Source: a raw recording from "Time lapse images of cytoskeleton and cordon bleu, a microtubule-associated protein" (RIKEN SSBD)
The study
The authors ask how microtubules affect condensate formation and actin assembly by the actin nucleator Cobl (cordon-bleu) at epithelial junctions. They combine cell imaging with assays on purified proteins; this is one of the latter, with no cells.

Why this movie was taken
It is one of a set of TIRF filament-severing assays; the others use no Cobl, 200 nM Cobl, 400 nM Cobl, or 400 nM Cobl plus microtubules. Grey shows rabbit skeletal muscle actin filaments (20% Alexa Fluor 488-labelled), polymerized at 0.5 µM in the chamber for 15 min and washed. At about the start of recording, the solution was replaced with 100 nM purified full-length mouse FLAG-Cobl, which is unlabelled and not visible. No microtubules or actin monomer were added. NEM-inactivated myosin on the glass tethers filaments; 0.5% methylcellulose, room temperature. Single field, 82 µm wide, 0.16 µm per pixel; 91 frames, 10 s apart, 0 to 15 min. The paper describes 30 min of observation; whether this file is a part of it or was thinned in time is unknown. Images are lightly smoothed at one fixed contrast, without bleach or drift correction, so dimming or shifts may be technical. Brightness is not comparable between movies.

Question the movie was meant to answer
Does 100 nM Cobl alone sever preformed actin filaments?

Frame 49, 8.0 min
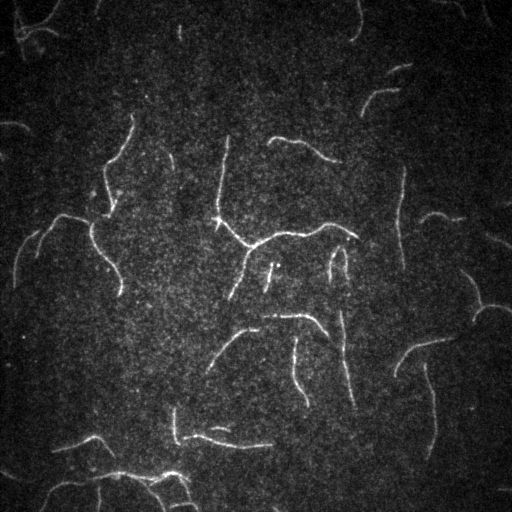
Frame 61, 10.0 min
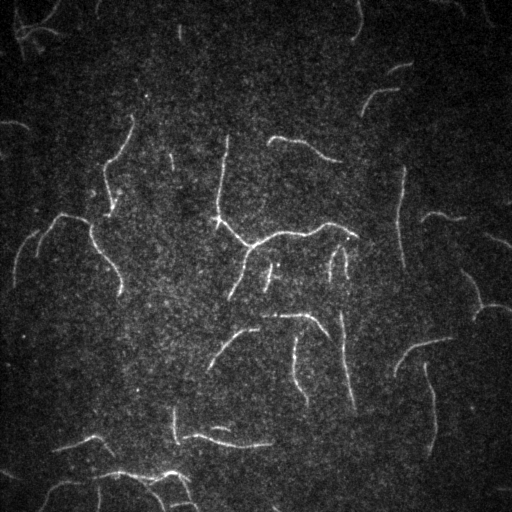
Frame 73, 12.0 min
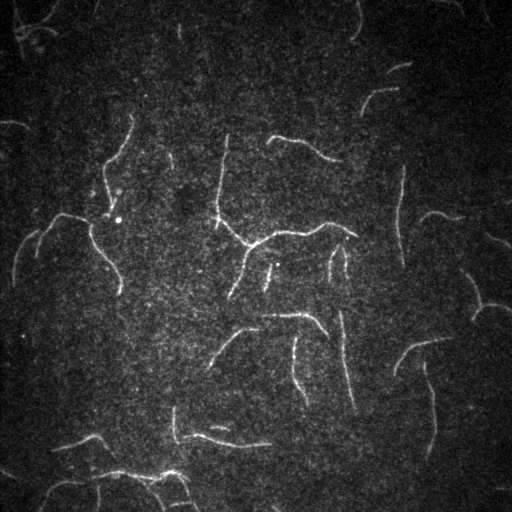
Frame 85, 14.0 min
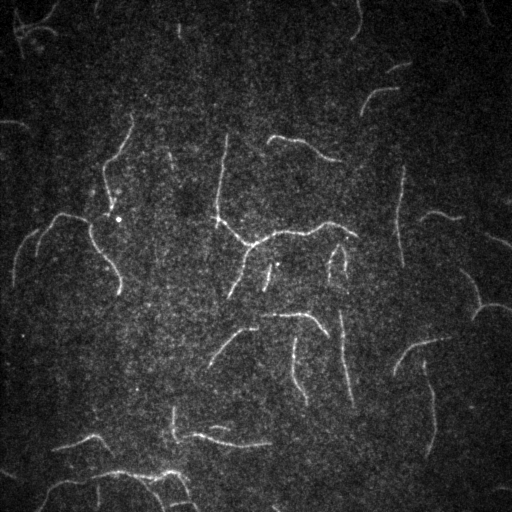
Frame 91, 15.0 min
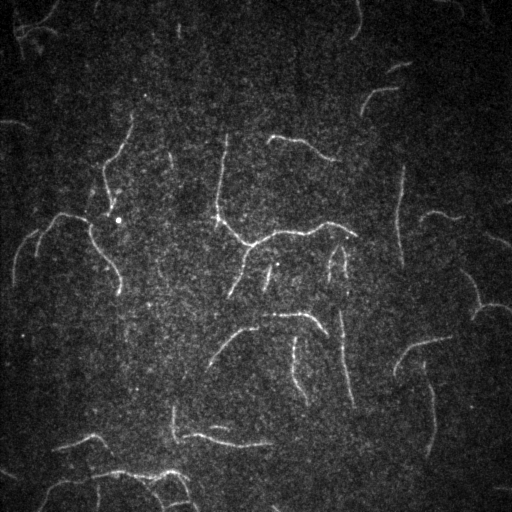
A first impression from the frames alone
All three accepted breaks lie toward the field margin, where illumination appears weaker. Frames: the three gaps that reach background are all peripheral, while the central fork and its neighbours, in the zone with the brightest background, stay continuous. Established: photodamage should rise with light dose. Inference: if background brightness tracks excitation, this pattern argues against light as the main cause of breakage and favours spontaneous or Cobl-driven cutting. The caveats are strong: there are only three events, dim filaments fall to background more easily, and the central filaments may be doubled and so hide cuts.

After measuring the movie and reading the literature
Three actin breaks are off-centre, probably by chance
In this test of whether the protein Cobl cuts actin filaments, three breaks lie away from the middle of the picture but not in its dimmest third, and across three movies breaks show no significant preference for dim or bright areas.

The reader saw three breaks away from the centre and argued that light was therefore not the main cause. The breaks largely exist; three events cannot carry that argument.

Two of three gaps are clear: the filament beside the hooked one and the peaked filament fall to about a fifth to a quarter of their filament's typical brightness. The third, on a thin lower strand, is partial (0.40) and appears only at relaxed or sharper settings. All three are 34 to 42 um from the centre, but so is much of the filament length: three of three beyond 25.6 um is expected about one time in five. Nor are they in the dim zone: none is in the dimmest third, and two are in the brighter half. The central fork holds, as the reader said, but a neighbouring arch leg in bright light thins, and the upper arch has a gap from frame 1.

I then pooled the three Cobl-alone movies, as the reader proposed. With a contrast-normalised criterion and synthetic gaps recovered at 89 to 100%, 27 gaps fell 10, 11 and 6 across dim, middle and bright thirds. The bright third is lowest at every detector setting (6 of 27, 9 of 40, 7 of 33), never significantly; matched for thickness, 16 gaps lean slightly the other way. The reader's refutation test is thus met only in the matched subset. A small deficit in bright light, perhaps from bundles hiding cuts, stays open.

The pool does bear on light. If damage rose in proportion to light, breaks should crowd the centre. The fitted exponent is near zero; resampling whole filaments puts its upper limit at 0.5 to 0.6, though another proxy reaches 1.05. Light as main cause is disfavoured, not excluded.

What cuts the filaments is untested. Strict gaps number 2 in 353 um at 100 nM, 12 in 377 at 200 nM, 13 in 224 at 400 nM, and 0 in 283 with microtubules added, which suggests Cobl. But there is one movie per condition, laser power is unrecorded, the microtubule movie faded less than 400 nM alone, and the no-Cobl movie gave only 78 um of stationary filament with no gaps, too little to exclude spontaneous breakage at 100 nM.

Light-driven severing (PMC11957145) and severing by a Cobl fragment (cited in PMC4559358) are in print; the source paper could not be read. A tilt of breaks towards filament ends is a weak lead. As a spatial finding, this is most likely chance.

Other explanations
Light as main cause (about 7%). For: labelled actin can be severed by light (PMC11957145). Against: fits above. Limits: background is an imperfect proxy (two backgrounds differ in processing), and one proxy's interval just includes 1.

Real protection of the bright centre, or excess in dim areas (about 8%). For: lowest counts in the bright third throughout. Against: none significant; radial percentile 0.506; thickness-matched mean leans the other way; central breaks at 400 nM (332,255), (300,297) and 200 nM (207,151).

Bundling hides central cuts. Not excluded; could itself produce the deficit, since bright filaments are often thick.

Detection bias against dim filaments. Unlikely: recovery is flat across thirds.

Spontaneous or shear breakage on the tethers. Not separable from Cobl at 100 nM. In the no-Cobl movie only 78 um on 14 traces stayed in place, with 0 gaps; at the 100 or 200 nM rate 0.4 or 2.5 would be expected, so zero says little, and selecting intact traces biases it down.

Lift-off or beading rather than a cut. Possible, especially for the partial third gap.

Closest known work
Nearest opened: PMC11957145 (passages). Light on fluorescent actin severs or disassembles filaments via reactive oxygen species, depending on light and fluorophore, and is flagged as a possible artefact. Same: the light rival. Differs: confocal networks, no Cobl; here no dependence on light was detected.

PMC4559358 (passages opened): cites earlier work in which a C-terminal WH2 fragment of human Cobl severs filaments. Same: Cobl-linked cutting. Differs: fragment, not full length; the cited work was not opened.

PMC3545444 (search abstract only): myosin filaments break actin by compressive stress. Differs: active motors; here inactivated myosin.

PMC7341751 (passages opened): Cobl in enterocytes; passages returned do not treat break position.

Left as new: nothing established, only a null on break position in 27 gaps from three movies.

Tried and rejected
- First automatic trace lost bright central filaments and gave false traces; replaced by pruned traces checked by eye.
- First-pass no-Cobl gaps discarded: they are filament movement. Stationary subset tried, too short.
- Strict detector misses beaded breaks at 400 nM; a sharper one finds 20 instead of 13 there and 4 instead of 2 at 100 nM, one of those 4 in the bright third. Strict rates are lower bounds.
- At the relaxed and sharp settings the microtubule movie has 1 call, not 0.
- My earlier wording that the microtubule movie bleached comparably to 400 nM alone was too strong: retention by third was 0.82/0.75/0.65 against 0.69/0.65/0.62. It lost less, so it is not a matched light control.
- Brightness retention falls towards the bright third in every movie, fitting brightness as a proxy for excitation, but filament thinning may contribute.
- Saturated pixels (12,108 over all frames) may hide partial cuts in bright bundles.

